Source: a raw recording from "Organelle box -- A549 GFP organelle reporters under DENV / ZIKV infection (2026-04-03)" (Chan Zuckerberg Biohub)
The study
Live A549 human lung adenocarcinoma cells, each well carrying one GFP-tagged organelle marker, were imaged in 3D every 6 h on a spinning-disk confocal, either uninfected (two wells) or infected with dengue or Zika virus.

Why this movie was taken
It is one of 9 Zika fields (well D2) with this marker, part of a collection that allows comparison with dengue (C2) and uninfected (A2, B2) wells. Left panel: GFP-tagged NCLN, an endoplasmic reticulum marker, as a maximum projection that may not span the whole cell depth (gamma 0.7, reduced in size; the brightest parts can saturate). Right panel: label-free phase of the same field, one plane. Scale 0.352 µm per pixel. Four frames, at 0, 6, 12 and 18 h after the first frame; filming began a few hours after virus was added, exact delay and dose not given. No channel shows which cells are infected. Cells can move, divide or detach unseen between frames. No correction for bleaching, drift or focus was added; fields of one well may overlap and are not independent replicates. The field was not chosen for what it shows.

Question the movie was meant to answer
Do the distribution and brightness of the ER marker, and the shape and number of cells, change over 18 h in a Zika-exposed well, and if so, how and in which cells?

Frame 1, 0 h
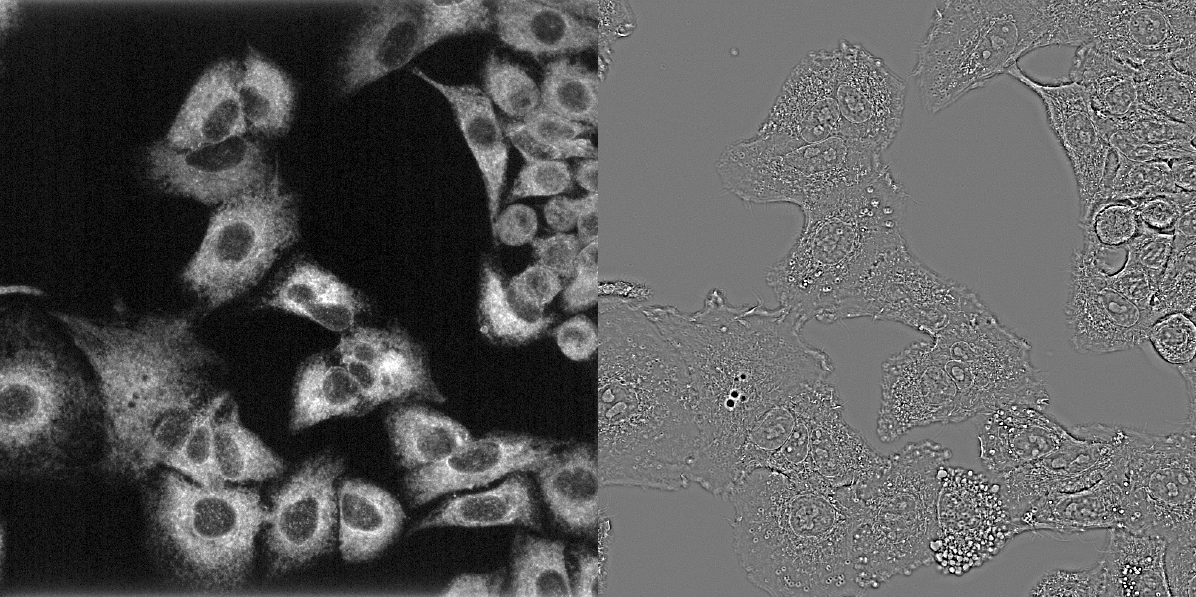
These A549 cells carry GFP on NCLN (nicalin), an ER membrane protein that, from other work, belongs to a translocon-associated complex helping insert multi-spanning proteins (PMC7505659). The ER is continuous with the nuclear envelope, so the marker reports both. Zika virus depends on this organelle: its polyprotein is threaded through the ER membrane, and its genome is copied in pockets formed from that membrane, often near the nucleus. The experiment asks whether this takeover visibly reshapes the ER and eventually costs cells.

Most cells still have an ER of ordinary layout, dense around a dark nucleus, outlined by a thin envelope, and thinning toward the spread edge. The population is already uneven. A large, flat cell has dim, dispersed ER with dark holes that match droplets or vacuoles in phase, while two neighbouring central groups, and one cell at the rim of the crowded side, concentrate NCLN on one side of their nuclei. One central cell contains several dark compartments of unequal size; two of them hold nucleolus-like bodies in phase, so these are probably nuclear lobes or a fragmented nucleus, and the smaller ones may be vacuoles. Compact cells crowd one side, a few of them round, either dividing or loosening. One lower cell is packed with vesicles or blebs in phase, yet keeps an intact-looking ER and nucleus.

Infection is unmarked and exposure already hours old, so these could be early viral effects. But one-sided, dense ER is also common in an uninfected well at this time, so ordinary variation in expression, thickness and health is enough to explain them.

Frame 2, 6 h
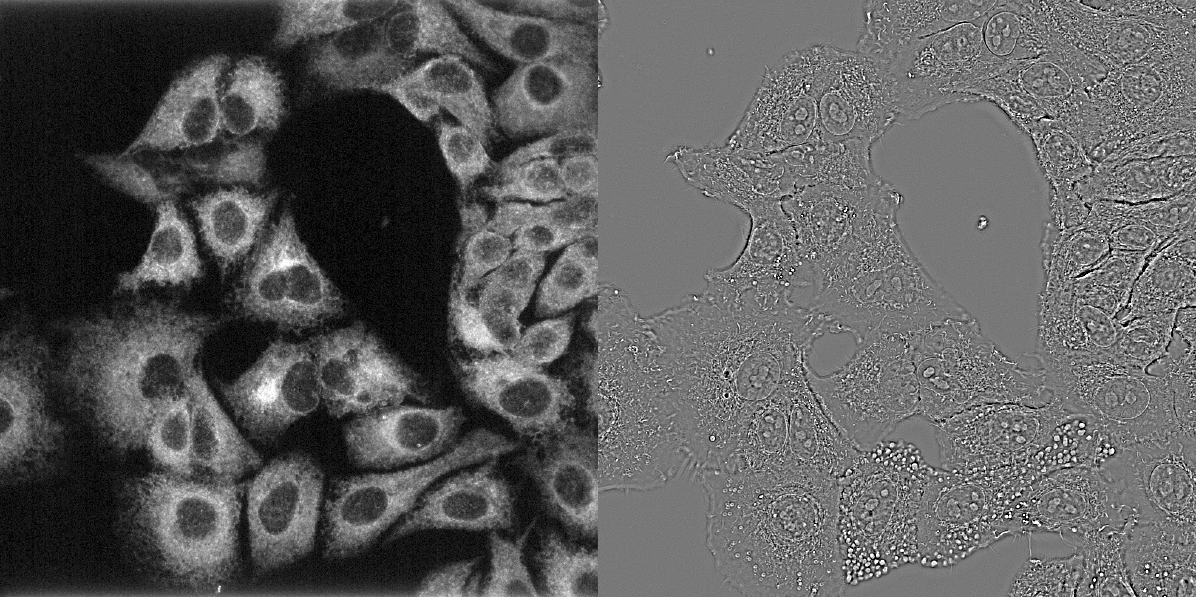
The cells are still spreading, moving and probably dividing, with no sign of the ER collapse or cell loss that a damaging infection could bring. Bare substrate has fallen from about 30% to 21% of the field. In the chain beside the gap, a dim cell and its neighbour, each with one nucleus at 0 h, have been replaced by two pairs of single-nucleus cells, most simply explained by two divisions. The crowded cells have flattened, none of the conspicuous round ones remains, and the sheet now nearly encloses the central gap. That favours cells settling or finishing division over dying, though some may have left unseen.

Most cells keep a graded ER and a clear nuclear envelope. In the central groups, NCLN has gathered into a compact patch to one side of the left cell's nucleus and, above, in the cleft of a bilobed or paired one, while its right-hand neighbour's bright patch has become broader and dimmer. Patches can therefore loosen as well as form. Each could be virus-remodelled ER, but also membrane packed around the centrosome or simply thicker cytoplasm. That neighbour survives with one main nucleus and small dark holes, making nuclear break-up from cell death less likely.

Refractile vesicles now crowd the edges of the cell next to the one that carried them at 0 h and lie scattered over others, if the row is followed correctly. Their ER lacks matching holes. Vesicles that change owner look more like surface or shed material than ER vacuoles.

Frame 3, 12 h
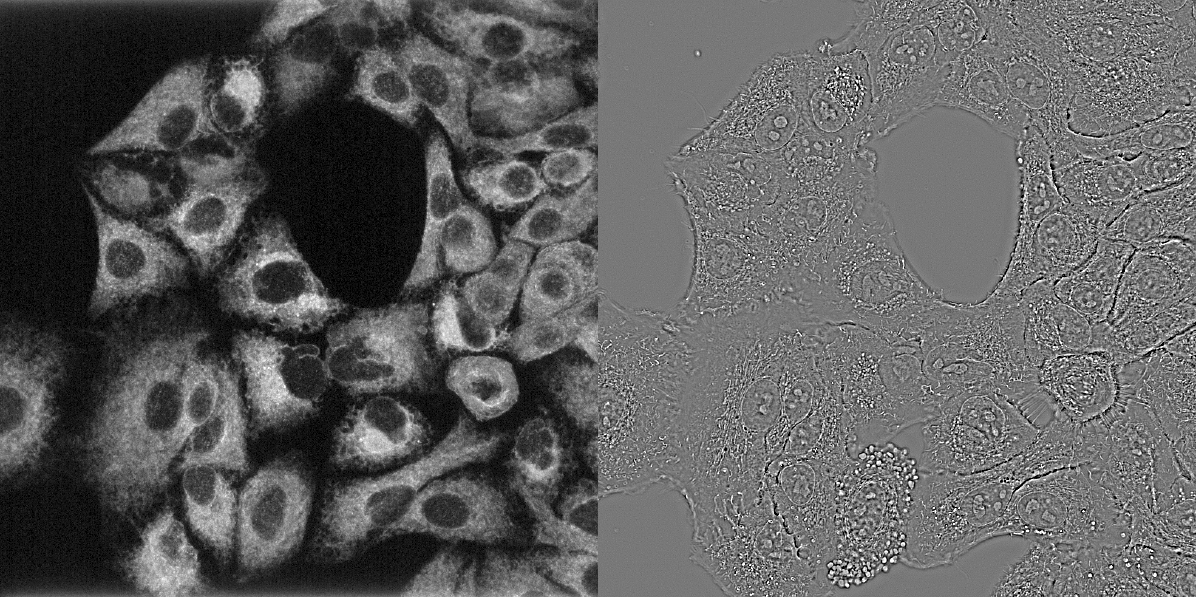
Several cells are now drawing their ER into a dense mass against the nucleus, the clearest reorganisation so far. The cell below the central pair, whose ER was evenly graded at 6 h if I am following the same cell, now has a compact NCLN patch denting its nucleus and a lacy, thinner periphery. One of the upper pair has gained a similar patch, now nearly three times its typical ER signal against two at 6 h, and become granular in phase. In other work on astrocytoma cells, Zika condenses the ER into a compartment beside a bean-shaped nucleus between 12 and 24 h (PMC8699624), so advancing infection is a plausible cause. Uninfected cells also make one-sided ER beside indented nuclei, however, so centrosomal packing or local thickening remains possible. Steady expression differences explain new patches less well.

The change is not uniform. In the left central cell the patch has broadened, and its nuclear envelope throws out thin loops; its partner's nucleus looks deeply folded and its NCLN stays diffuse. The dense crescent cell beside the gap has kept its mass since 0 h. Many neighbours keep ordinary ER.

Widespread cell loss is not evident, and the gap has narrowed from about 2,750 to 2,040 µm². One compact cell on the right, ringed by retraction fibres, is rounding, and phase no longer shows a nuclear outline in it, which favours division over detachment. The refractile vesicles now cover a single cell, whose ER still looks intact.

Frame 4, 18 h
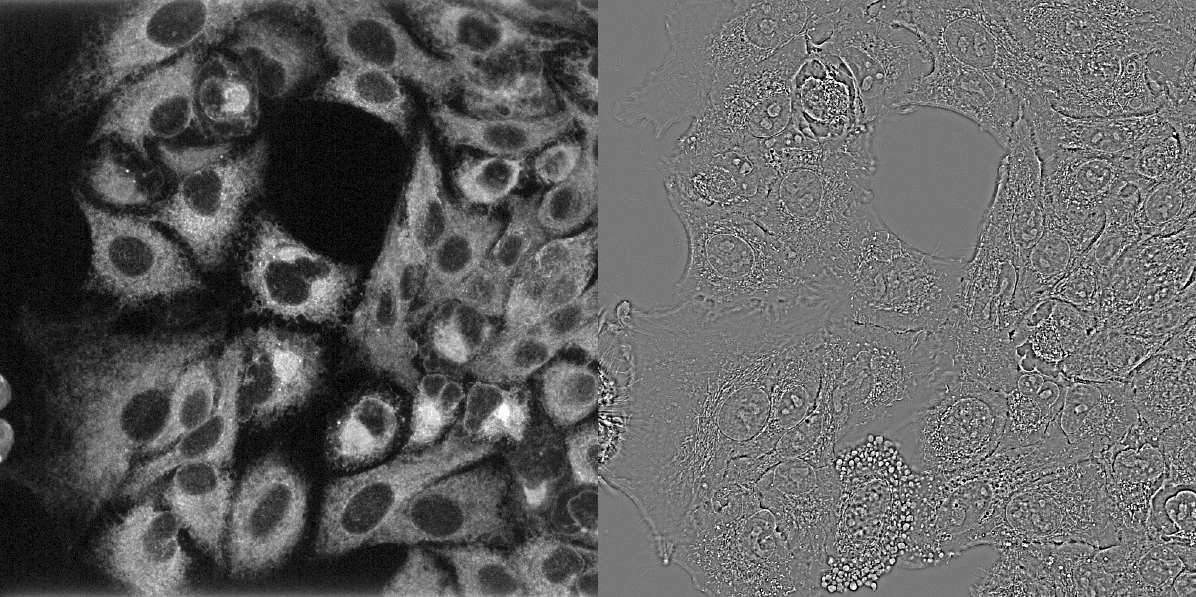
ER condensation is spreading and deepening: more cells now pack NCLN into a sharp mass that dents the nucleus. Below the gap, one cell has masses on two sides of a kidney-shaped nucleus; the cell under the former central pair has a broader mass. Two compact neighbours near the cell that was rounding at 12 h carry such masses too, one beside a nucleus split into two lobes. They may be its daughters, but the intervening division was not seen. This recurrence resembles the compact ER compartments and bean-shaped nuclei of Zika-infected cells in other work (PMC8699624). It is not specific: at the same time an uninfected well holds a small cluster of cells with dense one-sided ER of similar contrast beside indented nuclei. Only a viral stain could decide.

Some cells with masses now look damaged. The granular upper cell has shrunk and become refractile, its NCLN confined to a clump among dark vacuoles, suggesting it is dying. The crescent cell, dense since 0 h, has likewise become granular and contracted, with dark vacuoles around its mass. Vacuoles swollen from the ER precede one form of death in Zika-infected cells (PMC6971992), but the origin of these is unproven. The broad left-edge cell is no longer spread; two rounded bodies tethered by retraction fibres now sit at that edge, more like a dividing pair than a dying cell, though most of it lies outside the field. Only one of the central pair is recognisable; its partner may have moved or detached.

Ordinary ER persists in many cells, and the gap still narrows, to about 1,380 µm². The vesicle-covered cell persists, so its vesicles need not mean imminent death.

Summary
NCLN marks the ER membrane and the nuclear envelope joined to it. From other work, Zika builds its replication sites in that membrane, often beside the nucleus. At 0 h most A549 cells had ER graded outward from the nucleus, with a few uneven, NCLN-dense cells. By 6 h the crowded cells had flattened, two cells had probably divided, the sheet nearly enclosed a gap, and compact patches lay beside or between nuclei in a few cells, while one earlier patch had loosened. By 12 h several more cells had such patches, some with a thinned, lacy periphery. By 18 h more cells held dense masses denting or flanking their nuclei. The upper granular cell went from patch at 12 h to shrunken and refractile with a condensed NCLN clump at 18 h, and a cell NCLN-dense since 0 h also contracted among vacuoles. The broad left-edge cell rounded, probably to divide. Many neighbours kept ordinary ER, and the gap narrowed from about 2,750 µm² at 6 h to 1,380 µm² at 18 h. Virus-driven membrane remodelling is plausible, but infection was never shown and uninfected cells can make similar one-sided ER.

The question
Partly answered. NCLN distribution changes in a growing minority of cells, especially around the lower rim of the gap, in the centre and among compact cells to its right: an automated search for dense spots finds about 4, 6, 9 and 13 at successive times, some cells having two and a few spots being ordinary thick ER. The masses do not grow much brighter at their peaks. They broaden, or stand out because the rest of the cell dims. Average NCLN signal over the cell area falls about 11%, against 16–18% in one field of each uninfected well, so no gain in total marker is shown; the projection may be partial. Nuclei become indented, and two cells shrink with vacuoles by 18 h. No widespread cell loss is seen, and bare substrate falls from about 30% to 10% of the field, though movement and drift prevent a true survival count. Compared with three uninfected fields, the steady rise in masses is strongest here, but one of those fields also gains a small cluster by 18 h and another has many one-sided cells from the start. Two other Zika fields contain masses without such a steady rise. Density, field choice and viral effect cannot be separated without an infection marker.

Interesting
1. Cells with ER masses often neighbour one another at 18 h. This could mean local viral spread, sister cells sharing an infection, or shared crowding. The grouping is visible but untested, and the uninfected cluster weakens the viral reading. Test by frequent imaging with lineage tracking, a viral reporter and neutralising antibody.

2. Nuclei fold around the masses, and one envelope throws out thin loops at 12 h. The mass may press on the nucleus, or cytoskeletal rearrangement may shape both; in other work the centrosome organises the Zika compartment (PMC8699624). Indentation is clear in several cells; its cause is not. Test with lamin, microtubule, centrosome and double-stranded RNA stains, with and without nocodazole.

3. Refractile vesicles cover one lower cell at 0 h, its neighbour and others at 6 h, and mainly that neighbour at 12 and 18 h, over ER that looks intact. A change of owner favours shed or deposited material, or an overlying unlabelled cell, over one cell's persistent blebs. I am confident of the vesicles, less of the transfer. Test with a membrane dye, annexin V and 3D imaging, including uninfected wells.

